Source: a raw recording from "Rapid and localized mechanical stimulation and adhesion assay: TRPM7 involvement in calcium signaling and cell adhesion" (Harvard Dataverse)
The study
The authors briefly vibrate the soft gel beside human umbilical vein endothelial cells (HUVECs) with a glass probe and measure intracellular calcium. One series varies the gel coating; the other compares siRNA against the ion channel TRPM7 with non-targeting siRNA.

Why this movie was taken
It is one of many single-field recordings in the siRNA series, here a non-targeting control (siRNA 2 days earlier, from the file name), on fibronectin-coated 20 kPa polyacrylamide at 37 C. It was not picked as an example. Left: DIC. Right: same field, YPet/ECFP ratio of the Cameleon FRET sensor (higher = more calcium), log scale: blue <=1.5, cyan 2.0, green 2.7, yellow 3.7, red >=5. Brightness follows sensor fluorescence; colour in dim areas is unreliable. 40x widefield; pixel size not recorded (about 0.4 µm, inferred). 24 uneven frames over 606 s: every 30 s to 210 s (frames 1-8), a gap, then 286-336 s at 6-12 s intervals (frames 9-15), then every 30 s. The stimulus (about 207 Hz, about 6 µm from the cell edge per the paper) falls in the 210-286 s gap; vibration is not filmed and probe position not logged. Images are smoothed and background-subtracted, without bleach or drift correction.

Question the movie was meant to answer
Does the calcium ratio in the cell differ before and after the vibration, and if so where and for how long?

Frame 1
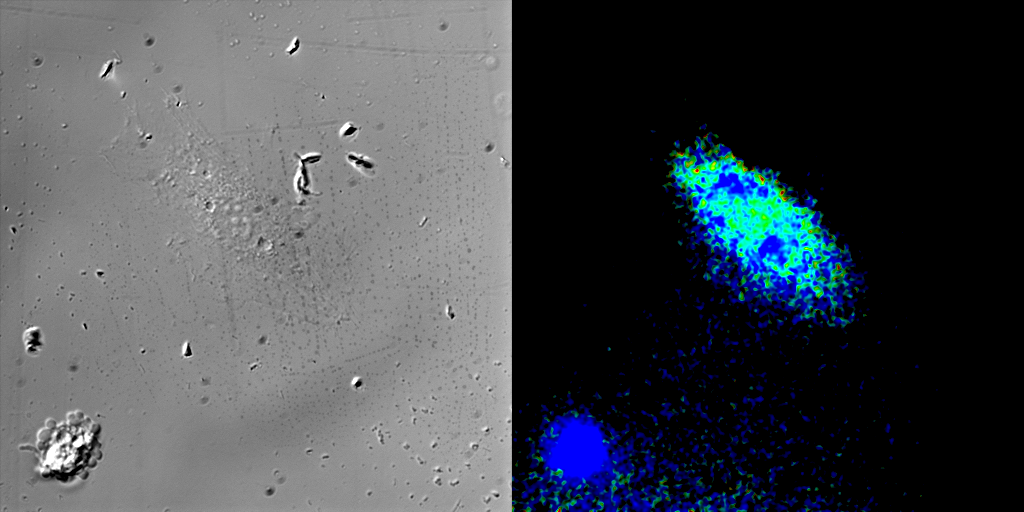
A single endothelial cell lies spread and elongated on fibronectin-coated gel, apparently without living neighbours, so any calcium response should be its own rather than relayed through cell-cell junctions. Resting endothelial cells are known to keep cytosolic calcium near 100 nM by pumping it out of the cell and into the ER. Force carried through integrins and the actin cytoskeleton can open mechanosensitive channels, with TRPM7 as the candidate here, and ER release through IP3 receptors can amplify the entry. Cameleon reports this because calcium-bound calmodulin folds onto its M13 peptide, raising FRET from ECFP to YPet. As a non-targeting control, this cell should retain TRPM7, and its calcium handling will be tested by vibrating the gel beside it.

Before the stimulus, the cell looks to be at rest: the ratio averages about 2 through the thick, vesicle-rich middle, with no coherent wave or hot region. High specks along the thin margin are probably noise from sparse sensor. Two low-ratio patches inside may be the nucleus or autofluorescent vesicles; one frame cannot decide. The rounded, blebbed cell nearby is probably dying or dead, and its uniformly low ratio may be autofluorescence rather than low calcium.

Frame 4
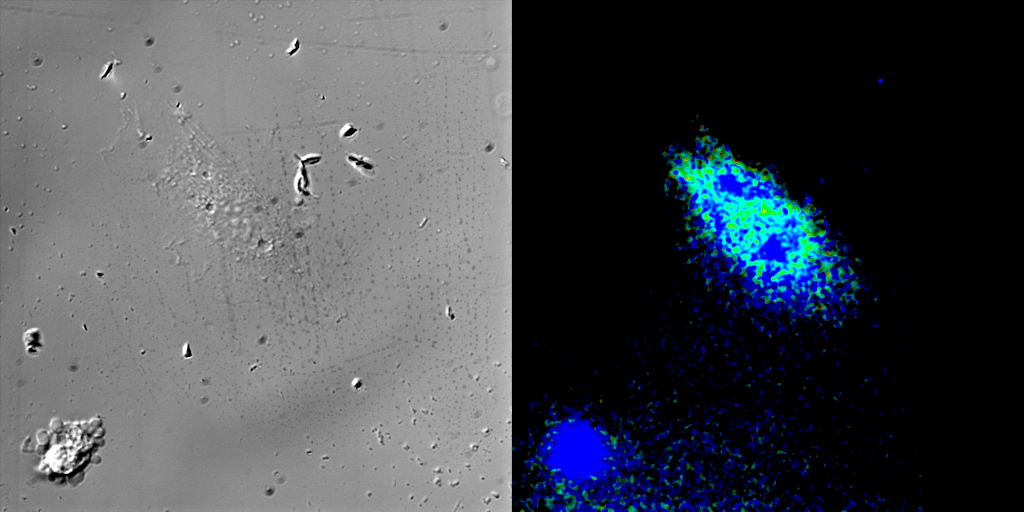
The endothelial cell holds its resting calcium level, with influx and ER leak apparently balanced by pumping. The ratio through its thick middle stays close to 2, and isolated high specks change place from frame to frame instead of growing or spreading. There is no visible spontaneous wave, although spikes shorter than the 30 s sampling could be missed. The cell-wide average slips by about 3% from the first frame, in the middle as well as the margin, so slow sensor bleaching is a likelier cause than a local calcium change.

The two low-ratio patches persist in place, so they are real structures. The lower one lies over a large vesicle in DIC, which favours autofluorescent or sensor-poor vesicles over a nucleus, at least there.

The narrow far end is already remodelling. Material at its tip gathers into a bump and moves about 4 µm toward the cell body along thin strands, which looks like a tail being withdrawn by actomyosin, although no marker reports the motor.

The rounded neighbour changes its blebs between frames, so it is not simply a dead remnant. Bleb turnover usually requires ATP-driven cortical actomyosin, so it is probably dying but still contractile. Its low ratio cannot be read as low calcium.

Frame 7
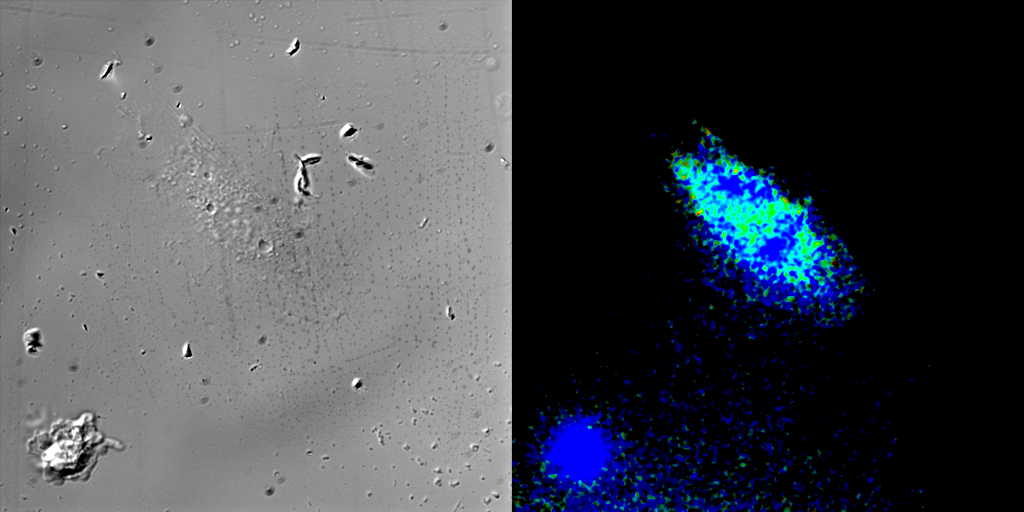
The endothelial cell still keeps calcium entry and removal in balance, giving a steady baseline before the vibration. From 120 to 180 s the cell-wide ratio stays at about 1.86 to 1.87, and no patch of higher ratio has an origin or travelling front, so there is no evidence of ER release or channel opening. The level sits about 4% below the first frame, and the thick middle shares the decline, so gradual YPet bleaching remains a reasonable explanation. The lower low-ratio patch again stays at the large vesicle while its outline flickers, consistent with a local sensor or autofluorescence effect rather than a calcium sink.

The far end continues to draw in: its bump rounds up and reaches roughly 6 to 7 µm nearer the body than at 30 s, with taut strands on both sides. The vesicle-rich body creeps very slightly the other way along the same axis, toward the broad thin end. Together these suggest slow polarised movement with the broad end leading, although the shifts are small.

The rounded neighbour keeps remodelling its surface: rounded blebs are plentiful at 120 s, but by 180 s many are less distinct and a finger-like process projects from one side. Its cortex is probably still contracting, though passive swelling or membrane tethering could contribute. The spread cell shows no accompanying calcium change.

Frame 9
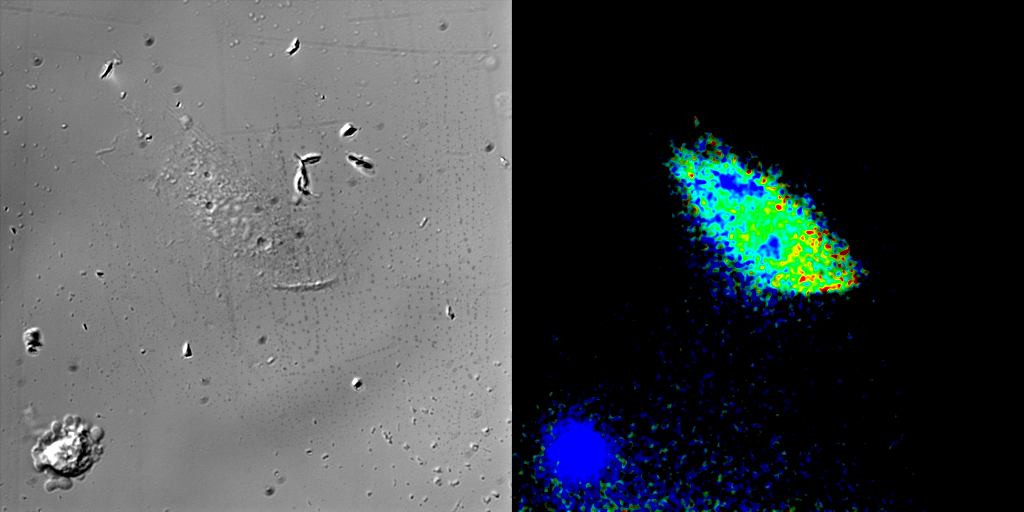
The endothelial cell has responded across the vibration gap: calcium is raised and its broad end has collapsed inward. The last baseline image, at 210 s, is still at rest; the first image after the stimulus, at 286 s, shows the ratio at the broad end up about 60%, from roughly 1.8 to 2.8, with many spots above 3.7. The rise grades to about 30% through the middle, near 2.3 to 2.5, and to about 7 to 14% toward the far end. This gradient suggests entry or release beginning at the broad end and spreading inward. In HUVECs stimulated with an earlier version of this device, removing extracellular calcium abolished most responses, and whole-cell rises also needed ER release (PMC3203865).

The thin lamella that reached the margin at 210 s is gone, and the edge now lies about 12 µm further in as a sharp line with a transverse ridge in DIC. The vesicle-rich body has also jumped about 0.6 µm toward the far end, against its earlier creep, as if one anchor had been lost. Calcium may have activated myosin through MLCK and pulled the edge in, or the probe and vibration may have detached it directly; the unfilmed gap cannot order them. Because the collapsed end is thicker, its rim values are less comparable with baseline than those of the middle.

The rounded neighbour has regained plump blebs. Its ratio sits at the bottom of the scale, so it could not reveal a modest change.

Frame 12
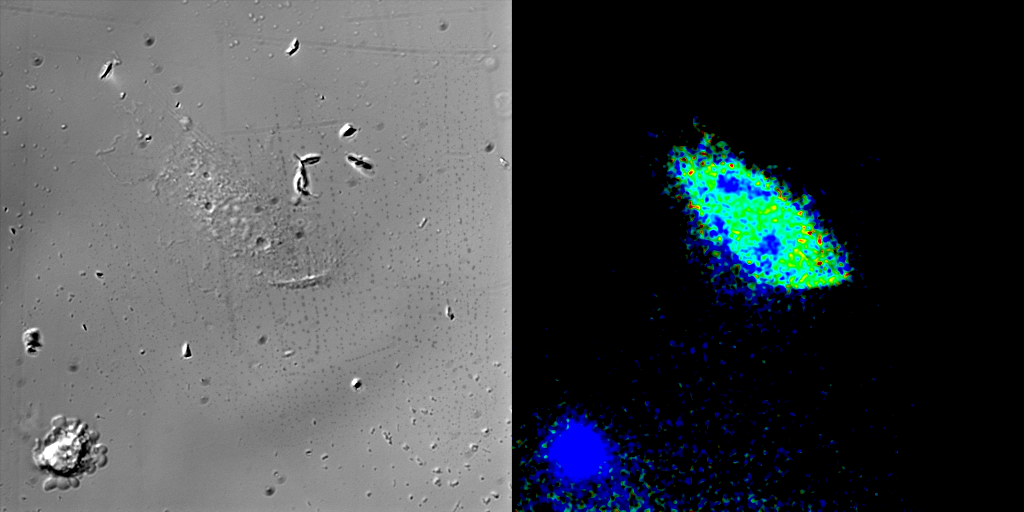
The endothelial cell is clearing calcium at the end where the rise was strongest, while the remaining excess spreads thinly through the rest of the cell. From 292 to 305 s the broad end falls from about 45% to 30% above baseline, roughly half its 286 s excess in log ratio. The middle holds its level at 292 s, then drops to about 13 to 20% above baseline. The far half does not fall with it: its small excess edges up, to roughly 10 to 15%, before any decline. That delay is modest but fits calcium, or a weak regenerative release, moving inward from a local source.

Recovery at the source probably reflects reduced entry or release, with PMCA and SERCA pumps removing calcium. It also argues against a large, persistent membrane tear. The low-ratio patch over the large vesicle partly fills in while calcium is high, so it contains some responding sensor mixed with a calcium-insensitive signal.

The collapsed edge has not stopped moving. Its ridge is drawn a further 1 to 2 µm inward and becomes more pronounced while calcium falls. Continued inward pull favours contractile tension acting on a freed edge, although the first detachment could still have been mechanical. The neighbour's blebs keep changing and its ratio stays at the bottom of the scale.

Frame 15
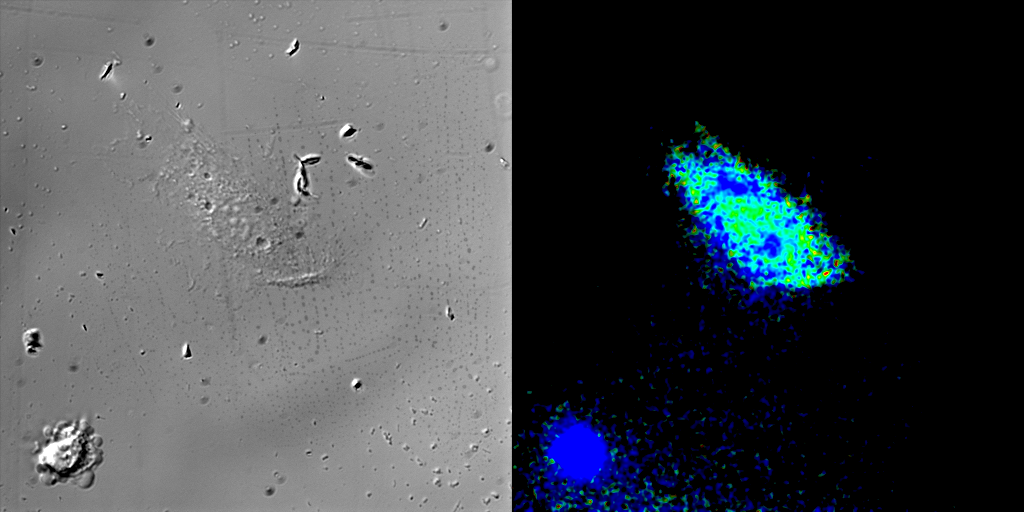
The endothelial cell has removed most of the excess calcium but has not finished. From 312 to 336 s the broad end stays about 15 to 20% above baseline, and the middle falls to about 4 to 11% above. The far half, last to rise, comes back close to rest. The fast clearance of the first 20 to 25 s is therefore giving way to a slower tail near the collapsed edge. PMCA and SERCA have probably caught up with a reduced source there, with a little continuing entry or slow extrusion leaving the residue; the end's changed thickness may also contribute. No second rise suggests repeated ER release.

The edge does not relax outward. The DIC ridge is still strong and its line lies slightly further in than at 305 s. Dim sensor signal beyond one side of it was already present in the first post-stimulus image and has not grown, so it is better read as a remnant of thin lamella than as new protrusion. Retraction therefore continues, more slowly, while calcium recovers, which suggests that tension or lost adhesion outlasts the signal that accompanied it.

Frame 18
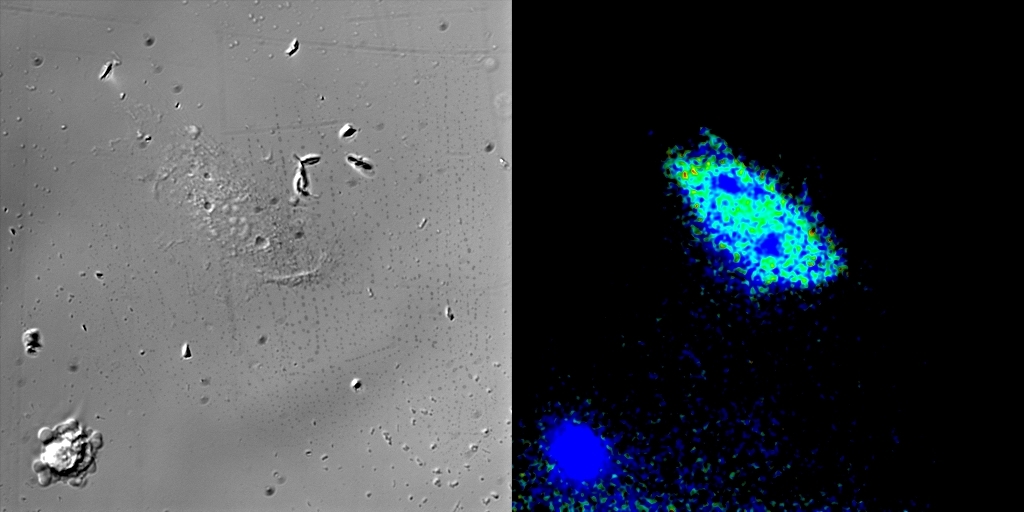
The endothelial cell is working off a slow residue of calcium. From 366 to 426 s the broad end falls from about 12% to 8% above baseline and the body averages about 6 to 9% above it, so entry and pumping are close to balance but not yet back to rest. No second rise appears over these 90 s, so the visible response is a single transient with a fast phase and a slow tail. High specks at the far end at 426 s look like margin flicker. The patch over the large vesicle returns to the bottom of the scale, as expected when the responding sensor around it loses calcium.

The broad end keeps reorganising without respreading. The ridge lies about 4 µm inside its first post-stimulus position, its ends curve into an arc, and the margin outside it becomes ragged, with fine strands running outward. These resemble retraction fibres left by a withdrawing edge. At the opposite end the bump resumes its movement, about 3 µm toward the body over this minute, so both ends are now drawing in. The vesicle-rich body drifts slightly toward the far end, the reverse of its creep before stimulation, as might follow if the broad end no longer pulls effectively.

The neighbour keeps reshaping its blebs, while its ratio remains too low on the scale to report calcium.

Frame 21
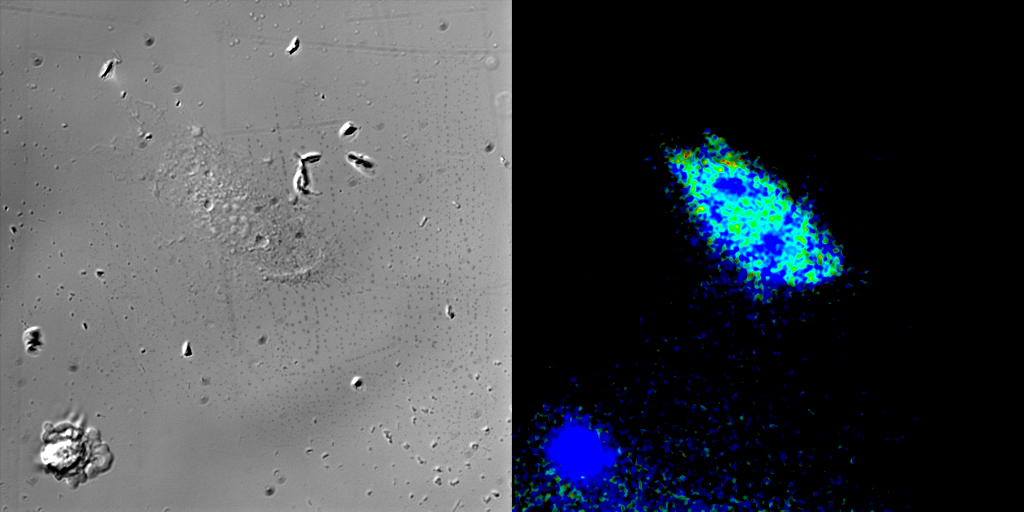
The endothelial cell is now close to its resting calcium level, and the collapse of its broad end has nearly run its course. From 456 to 516 s the broad end reads only about 4 to 6% above the pre-stimulus level, the cell average is about 1.92 to 1.94, and there is no second transient. The high specks at the far end fade and reappear in the sparse margin, so they are probably noise rather than local channel opening.

The DIC ridge fades and curves into an arc but hardly moves, lying about 4 to 5 µm inside where it first appeared. The dim sensor signal outside the ragged edge varies without increasing, and fine radial strands persist beyond it. The inward pull has probably come into balance with the remaining adhesions, or is weakening; renewed protrusion is not visible. Calcium therefore nears rest without the lamella being rebuilt. The low-ratio patch at the large vesicle flickers within its baseline range.

The rounded neighbour's blebs shift and cluster mostly on one side by the end, with one large swelling there, so its cortex is probably still active or losing its attachment to the membrane. Its ratio stays at the bottom of the scale.

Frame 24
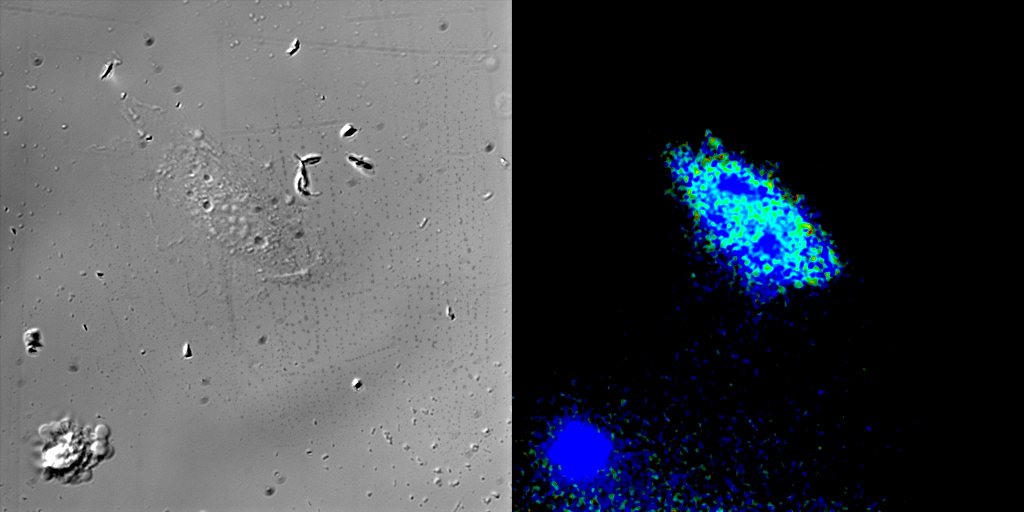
The endothelial cell ends the recording at its resting calcium level, with no second transient. From 546 to 606 s the cell-wide ratio slides from about 1.89 to 1.84, matching the last image before the vibration rather than falling below it. The decline is diffuse, so it may combine the end of the slow calcium tail with gradual sensor bleaching like that seen at baseline. The bright rim specks still change place and remain probable noise.

The broad end has not respread. Its DIC ridge persists as a short, fainter arc in nearly the same place. The dim, low-ratio signal beyond one side has been present since the first post-stimulus image without growing, so it is probably a remnant of thin, sensor-poor lamella. At the far end the bump edges a little further toward the body. Fine strands beyond it become clearer, which fits retraction fibres from a withdrawing tail better than protrusion, although focus could contribute.

Overall, calcium was raised in the first post-vibration image, most at the collapsed end; about half of that excess was gone within 20 s, and the rest faded over roughly three minutes. The unfilmed onset hides its full duration, and this control alone cannot implicate TRPM7. The neighbour keeps blebbing, and its ratio is too low on the scale to report calcium.

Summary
The endothelial cell keeps resting calcium low by pumping it out and into the ER. Stretch through its adhesions can open channels, with possible ER release. For the baseline (0 to 210 s by the recording schedule), its ratio averaged about 1.9, near 2 in the middle, with no wave and a slow drift of about 6% that may be bleaching. In the first post-vibration image, at 286 s (frame 9, labelled 211 s), calcium was raised: about 60% at the broad end, 30% through the middle and 7 to 14% toward the far end. That end had also collapsed inward by about 12 µm to a sharp edge with a DIC ridge, and the cell body had jumped about 0.6 µm away from it. The excess at that end halved by about 305 s (frame 12, labelled 290 s), was still about 15% at 336 s, and faded over roughly three minutes, probably through PMCA and SERCA, with no second transient. By 606 s the ratio matched the 210 s level. The edge kept drawing in by another 4 to 5 µm until about 486 s, then stalled; it did not respread.

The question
Answered for this cell, except for the unfilmed gap. The ratio does differ: frames 1 to 8 are at rest, frame 9 is clearly higher, and the decline runs through frame 15 (336 s) with a weak tail to about frame 20 (486 s). The rise was strongest at the collapsed end, moderate in the middle and small at the far end, where it peaked slightly later, about 292 to 312 s, consistent with spread from a local source. Published work with an earlier version of the device calls a response global when the far region rises at least half as much as the near one (PMC3203865). If the broad end faced the probe, this response was mainly local. Onset, true peak and total duration fell in the gap, the probe position is unlogged, and the collapsed end became thicker, which may bias its ratio. The middle, whose shape changed little, confirms the rise. The rounded neighbour sits at the bottom of the scale and is no control for optical shifts. One control cell cannot test TRPM7.

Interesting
1. The collapse outlasts the calcium signal: the edge moves inward for about 200 s and the ridge is still there at 606 s. Three other non-targeting recordings from the series show calcium rises without loss of spread area, so collapse is not a necessary part of the response. Calcium may have triggered actomyosin contraction, or the probe may have detached the edge, letting tension draw it in; the body's recoil fits a lost anchor either way. The persistence is clear, the cause is not. Film through the stimulus with labelled actin and traction beads, with and without BAPTA or blebbistatin.

2. The far end withdraws on its own. A bump there moved about 7 µm toward the cell body before the vibration and a similar distance afterwards, leaving fine strands that are probably retraction fibres. Before the stimulus the body crept toward the broad end; afterwards it drifted back. The cell may have been migrating with the broad end leading until that lamella collapsed. Confidence is high for the bump, low to moderate for the migration reading. Use a membrane label and longer unstimulated recordings.

3. The rounded neighbour reshapes its blebs throughout, so its cortex is probably active despite likely dying. Its ratio stays low, which may be autofluorescence rather than calcium. Confidence is high for the reshaping, moderate for the rest. Test with annexin V, propidium iodide, a ROCK inhibitor and ionomycin.

